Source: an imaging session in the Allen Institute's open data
# Inhibition between the pictures: gap-preferring interneurons at the top of mouse visual cortex

In the primary visual cortex of this mouse, a third of the inhibitory neurons became more active when there was nothing to see. They climbed in the half second between flashed pictures, were cut off by each picture, and kept climbing when a picture failed to appear. They were the majority near the cortical surface and absent from a plane about 200 µm down.

Such a climb is easily read as anticipation. This session offers a partial, unplanned test, because the mouse gave up its task halfway through but went on running in bouts. The climb before each picture was the same size after it quit. The same cells also stayed active through five minutes of blank screen. The simplest reading is that these cells are steadily active, more so during running, and that pictures hold them down.

## The circuit and the experiment

Cortical inhibition comes from several families of cells. As known from other work, parvalbumin (PV) cells inhibit the bodies of excitatory neurons, and somatostatin (SST) cells inhibit their dendrites. VIP cells, commonest in the upper layers, mainly inhibit SST cells and are inhibited by them in return. Layer 1 holds further types, including neurogliaform cells. Here all the families carried the same calcium indicator, jGCaMP8s. They can be compared side by side, but any family name attached to a cell below is a guess.

The account rests on 398 cell bodies in one five-month-old male. They were imaged about 11 times a second in eight planes, from 36 to 322 µm deep, in a column 400 µm wide. Activity is given as percentage fluorescence above baseline (ΔF/F), and differences in it as points. Shading and error bars in the figures are standard errors across trials.

The mouse was head-fixed on a running disc. For an hour, one of eight natural images flashed for 250 ms every 750 ms, and licking when the image changed earned water. There were 242 changes, and 185 flashes were omitted without warning. Five minutes of grey screen came before and after the task, and a movie ended the session. In this protocol, this stage replaces the training images with a new set. Visual responses began about 50 ms after the logged image onsets, so the stimulus and imaging clocks agree.

## Gap cells and flash cells occupy different depths

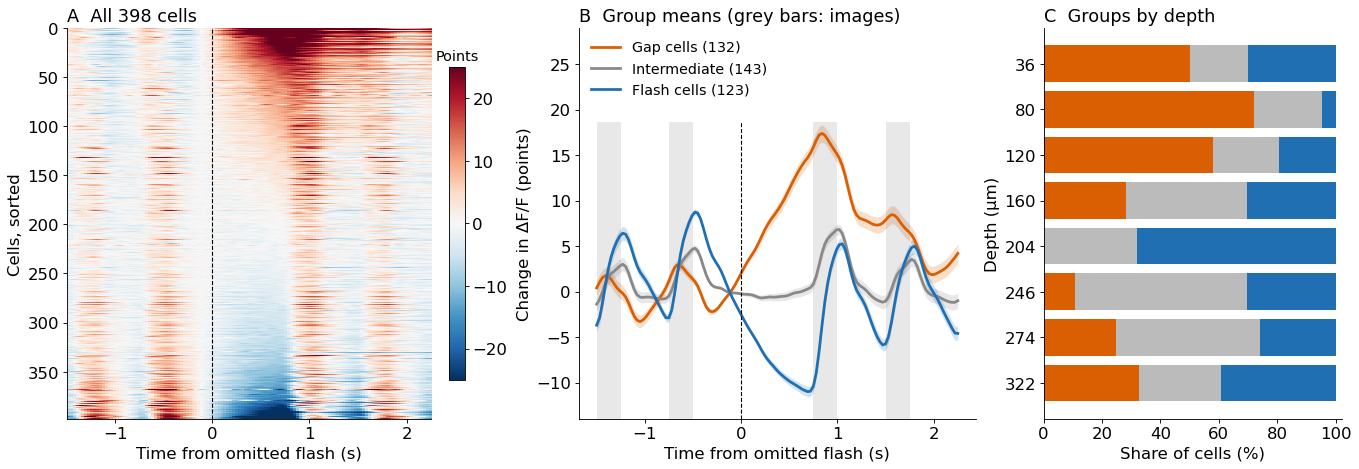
A missing flash pulled the population in two directions (panels A and B). Over the extra blank time, 132 cells (33%) rose, by 14 points on average. I call these gap cells. Another 123 (31%) fell, by 11 points, as their response to the last picture died away. I call these flash cells. The remaining 143 did neither reliably. The groups are the ends of a continuum, but a cell's place on it was stable: responses to odd and even omissions correlated at 0.97 across cells. Randomly chosen times never yielded more than three responsive cells.

Depth strongly predicted the group (panel C). Gap cells made up 61% of interneurons from 36 to 120 µm, peaking at 72% at 80 µm. At 204 µm there were none among 50 cells, and 68% were flash cells. The trend then partly reversed, with gap cells making up 28% at 274 and 322 µm.

The surrounding mesh of inhibitory axons and dendrites, the neuropil, was layered in the same way. It brightened by about 4 points during omissions at 80 µm and dimmed by about 3 at 204 µm. Its light cannot explain the cells' omission responses, since in uncorrected fluorescence gap cells rose 15 points while their immediate surroundings rose 2.

The layering probably reflects where the families live. Superficial gap cells fit the position and known behaviour of VIP cells, and flash cells are plausibly PV and SST cells. But half of the 30 cells at 36 µm were also gap cells. That plane is in layer 1, where VIP cells are a minority, so the preference for gaps may extend to other families.

## Repeated pictures suppress gap cells from the first minute

In the ordinary flash cycle, gap cells reached their low point about 0.2 s after a picture disappeared. They then rose for the remaining 0.3 s of grey and turned downward about 0.1 s into the next picture. A simple comparison of before and after a flash hides this suppression, because the cells are still near their peak when it is made. By that measure 341 cells were excited and only 7 suppressed. Compared with what happened when the flash was left out, 129 cells were suppressed, and 127 of them were gap cells, almost by definition.

The suppression was unexpected at this stage of learning. Garrett and colleagues (2020, eLife, PMC7043888) found that VIP cells ramp between familiar images, but are driven by novel images and show little activity when those are omitted. Here the familiar pattern appeared with a nominally new image set. It was there from the start, though somewhat weaker at first. During running, the rise before each flash was 4.3 points in the first minute, against 5.3 over the whole hour. The omission response during steady running was 16 points in the first five minutes, 20 in the next 25, and 17 in the second half hour.

A changed image held gap cells down less at first. In its first 0.3 s they rose 5.2 points, against 2.1 for a repeated image and 5.8 with no image at all. That average hides a split. The change still suppressed 39 gap cells, mostly superficial ones, but briefly excited 37, many of them deep. Stray neuropil light may account for half or more of the excited group.

The likely source of the suppression is inhibition from image-driven interneurons. VIP cells are known to be suppressed by high-contrast gratings, which SST cells prefer (Millman and colleagues, 2020, eLife, PMC7591255). Why novelty did not override it here is open. Novelty-driven VIP cells could be hidden in the other two groups, although those make up only 28% of the cells at 80 µm. The record of this session also cannot confirm that the mouse had never seen these images.

## The omission response resembles the start of a lasting state

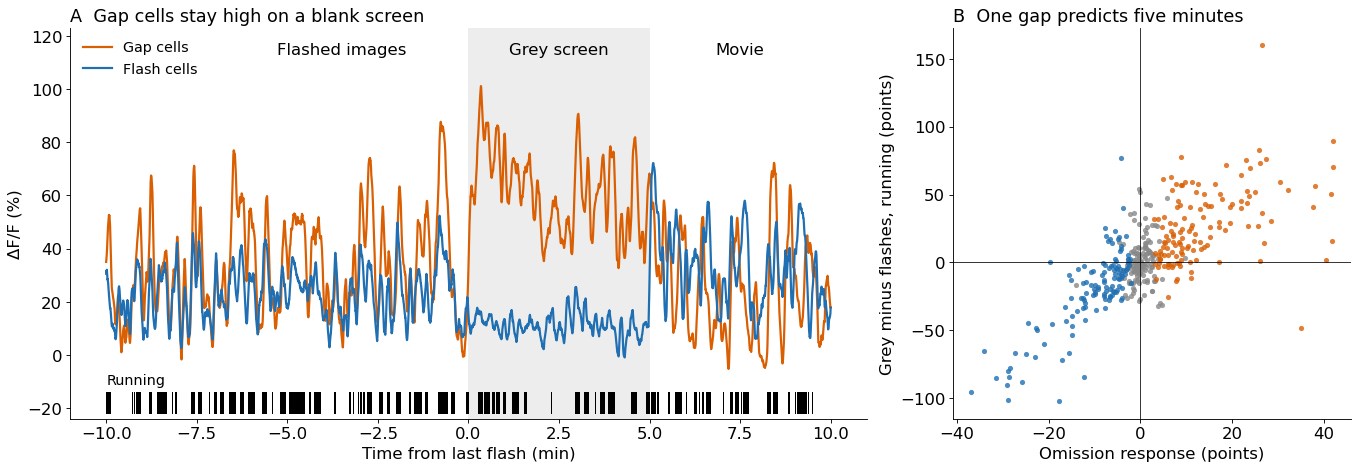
A cell that signals a broken expectation should fall quiet once a blank screen is no longer surprising. Gap cells did not (panel A). With the mouse running, they averaged 51% ΔF/F over the last ten minutes of flashes and 78% on the grey screen that followed. They were still at 75% in its last two minutes, and dropped to 33% during the movie. With the mouse standing still, the values were 20% for flashes, 50% for grey and 18% for the movie.

Flash cells did the reverse. During running they averaged 34% for flashes, 13% for grey and 49% for the movie.

Across all cells, the response to one missing flash predicted the response to five minutes of grey, with a rank correlation of 0.72 (panel B). The same relation held for the grey screen before the task began (0.62). Gap cells' omission response also did not depend detectably on which image was missing.

An omission therefore seems to let each cell start drifting toward its own blank-screen level. This agrees with a study of passively stimulated mice, in which ramps were present in naive animals and reflected recovery from the preceding stimulus (Science Advances, 2026, PMC13496207).

The preference for grey was weaker before the task. Gap cells in the running mouse were then 7 to 16 points higher on grey than during the first flashes, depending on how their shifting baseline is estimated. After the task the difference was 27 points. The cells may rebound after an hour of stimulation, or the animal's arousal may have differed.

## The climb follows running and survives quitting

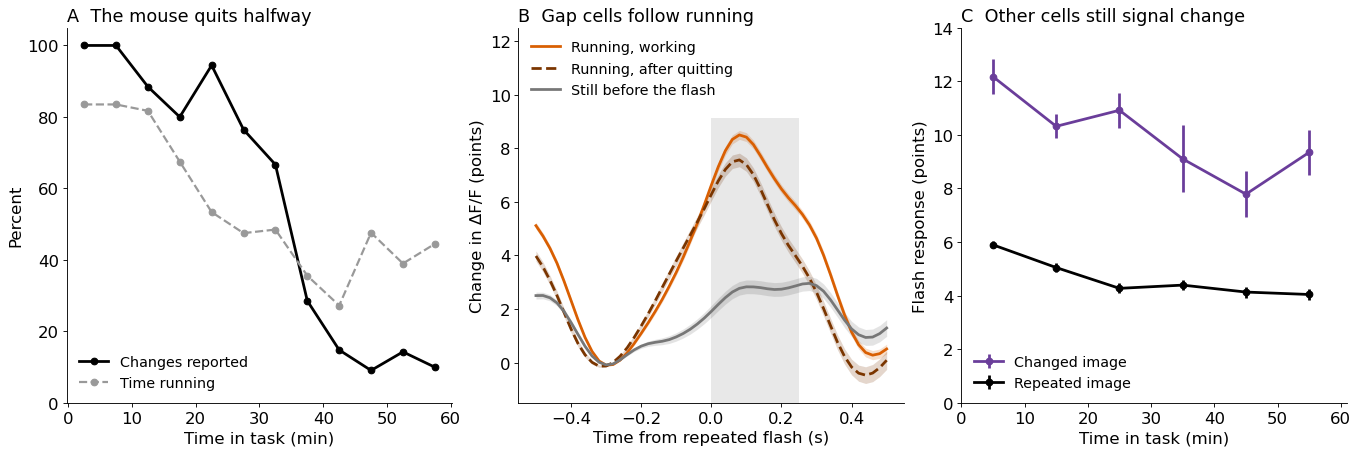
The mouse reported 96 of 108 changes (89%) in the first 30 minutes, and only 17 of 111 (15%) after minute 35 (panel A). It did not fall asleep, and still ran for 39% of that late period, faster than before (41 against 27 cm/s). It often touched the lick spout during these runs, with little regard to the flashes. Its gait changed too. While working, it braked by 12 cm/s at the average repeated flash, as if preparing to lick. After quitting it braked by only 5.

Gap cells took little notice (panel B). During running, their rise before each flash was 5.3 points while the mouse worked (95% interval 4.9 to 5.6) and 5.3 after it quit (4.7 to 5.9). The two periods also agreed at matched speeds. When the mouse had been standing still, the rise shrank to 1.7 and 1.2 points, and it vanished if the mouse stayed still through the flash. It also grew with speed, from 3.0 points at a slow walk to 5.6 above 40 cm/s.

The rhythmic gait might itself have produced a rhythmic signal. But the rise was still 4.2 points on cycles in which the mouse did not speed up between flashes. Nor was running essential for the longer climb during omissions, which reached 18 points in the running mouse and 12 when it had been still (9 if it stayed still).

A probable mechanism is a steady excitation, strengthened by movement, that each picture interrupts. With stronger excitation, cells would recover soon enough to rise within the half-second gap. With weaker excitation, they would need the longer gap of an omission. Acetylcholine is one candidate, since cholinergic axons in visual cortex signal locomotion and do not respond to visual stimuli (eLife, 2024, PMC11281783). The flash interval never varied, so a timing signal learned in earlier training cannot be excluded. It would have to persist when the animal no longer used it.

## The other interneurons keep signalling changes that the mouse ignores

The 266 flash and intermediate cells responded about twice as strongly to a changed image as to a repeated one (panel C above). Their responses were 11.0 against 5.1 points while the mouse worked, and 8.3 against 4.1 after it quit. The ratio hardly moved, from 2.2 to 2.0, while performance collapsed.

Across the whole population, 239 cells responded more to a change than to the flash before it, and only 5 responded less. The advantage lasted a single flash. Around ignored changes, where there was no reward to confuse matters, successive responses were 3.4 points before the change, 8.0 at it, and then 2.8 and 4.2. Adaptation of image-specific excitatory inputs is the likely cause, with a new picture reaching these cells through rested synapses.

A slower decline ran over the hour. Responses to repeats fell from 5.9 points in the first ten minutes to 4.0 in the last. Most of that fall had occurred by 30 minutes, before the mouse quit. It may be habituation, but less running and slow changes in cell brightness could also contribute.

These cells also carried image identity. The response differed between images in about 90% of flash cells, compared with half of gap cells. Tuning was broad, and the typical flash cell was excited by all eight images. Even so, the population's activity identified a repeated image on 98% of held-out flashes while the mouse worked and 97% after it quit, where chance is 12.5%. Those figures include signal lingering from earlier repeats; the rise evoked by one repeat alone gave 68% and 61%. Cells that each pool a slightly different set of excitatory neighbours would behave this way.

The change signal did lose some reliability. On single held-out trials, the population distinguished a change from the preceding repeat 94% of the time for early reported changes, mostly during running, and 79% for late ignored ones, mostly at rest. That loss is modest beside the loss in behaviour, which suggests that the failure to respond arose mostly beyond this circuit.

## Running recruits nearly every cell, at two speeds

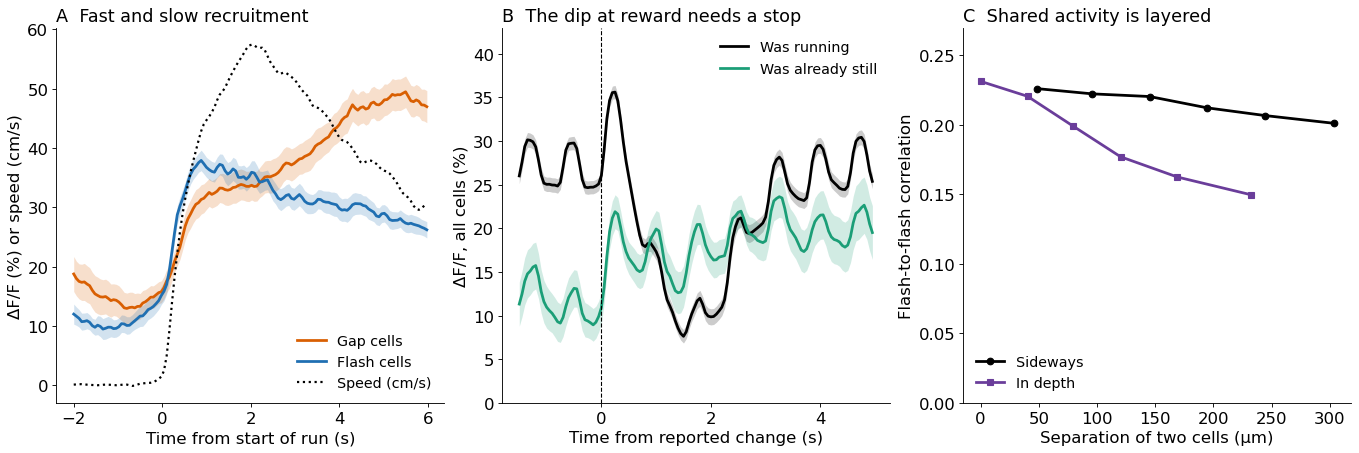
Running raised the activity of 363 cells (91%) and lowered that of only 13. The population averaged 11% ΔF/F in stillness and 32% in running, a difference about twice the response to a changed image. Flash cells rose along with gap cells. This contradicts a simple scheme in which running activates VIP cells and so silences other interneurons. It agrees with the finding that VIP, SST and PV cells all increase with locomotion during visual stimulation (Pakan and colleagues, 2016, eLife, PMC5030095). The flash cells' gain depended on the pictures, however. Running added 19 points to them during the last flashes and only 5 on the grey screen, whereas gap cells gained about 25 in both.

The groups differed in timing (panel A). Across 30 sustained runs, mostly late in the session, flash cells jumped from 10% to 37% within a second and then sagged. Gap cells stepped from 14% to 32%, paused, and climbed again to 48% after five seconds, when the mouse was already slowing. Among cells that clearly tracked running, the typical flash cell reflected the last 0.3 s of movement and the typical gap cell the last 2 s. Each cell's timescale was consistent between the early and late parts of the session (rank correlation 0.82).

The balance of activity thus shifts toward gap cells as a run continues. A slow neuromodulator acting on top of fast synaptic drive could do this. Slower calcium clearance in gap cells could explain much of their longer timescale, though not the delayed second climb.

Stopping accounts for much, but not all, of what looks like a dramatic reward signal (panel B). When the running mouse reported a change and stopped to drink, 364 cells fell, and the population dropped by 17 points within two seconds. Over the same time, 77 unrewarded stops lowered it by 11 points, and the 14 made while the mouse was still working by only 6. The difference lay mainly in gap cells, which fell 24 points at rewarded stops and 14 at unrewarded ones. On the 29 reported changes when the mouse was already still, the population started low and instead rose by 6 points. Reward alone did not lower activity, but drinking, or an accompanying shift in arousal, may hasten the loss of movement-related drive.

## Shared activity spreads sideways more than downward

Interneurons' activity levels fluctuated together from flash to flash, even after allowing for image and running speed (panel C). Pairs at similar depth correlated at 0.22 when 20 to 100 µm apart, and still at 0.20 when more than 250 µm apart. Pairs stacked vertically and 200 µm or more apart correlated at only 0.15. Image preferences followed the same pattern. Their similarity was 0.39 for near neighbours, 0.37 across the field and 0.19 across depth.

Group mattered more than sideways distance. At similar depth, two gap cells correlated at 0.32, two flash cells at 0.22, and a mixed pair at 0.13. Gap cells mainly shared slow swings; quick flash responses agreed best among flash cells. The decline with depth also held within each group, so it does not merely reflect the changing mix of cells. Cells seen twice do not explain it either, since the 42 pairs that overlapped in adjacent planes were no more correlated than other neighbours.

The likely cause is input that spreads widely within a layer and favours particular cell types, although shared arousal and neuropil light probably raise all these values. The positive correlation of mixed pairs is a caution for the mechanism proposed above. If flash cells do inhibit gap cells, shared drive outweighs that inhibition from moment to moment, and this recording shows no connection directly.

## What the session supports

In this one mouse, inhibition in the upper cortex alternated between two overlapping sets of cells. Mostly deeper cells followed the pictures, told them apart and emphasised changes. Mostly superficial cells took over when the screen was blank, especially during running. Both patterns continued when the mouse stopped working. If the gap cells are largely VIP cells, my guess is that they raise the sensitivity of the cortex whenever a moving animal has little to see.

Arousal was not measured independently, so effects credited to running may partly belong to the alertness that accompanies it. Quitting happened once and is entangled with time and satiety. The tissue also drifted, sideways and by 2 to 6 µm in depth. Cells at the border of the image, some of which slid out of view, were left out.

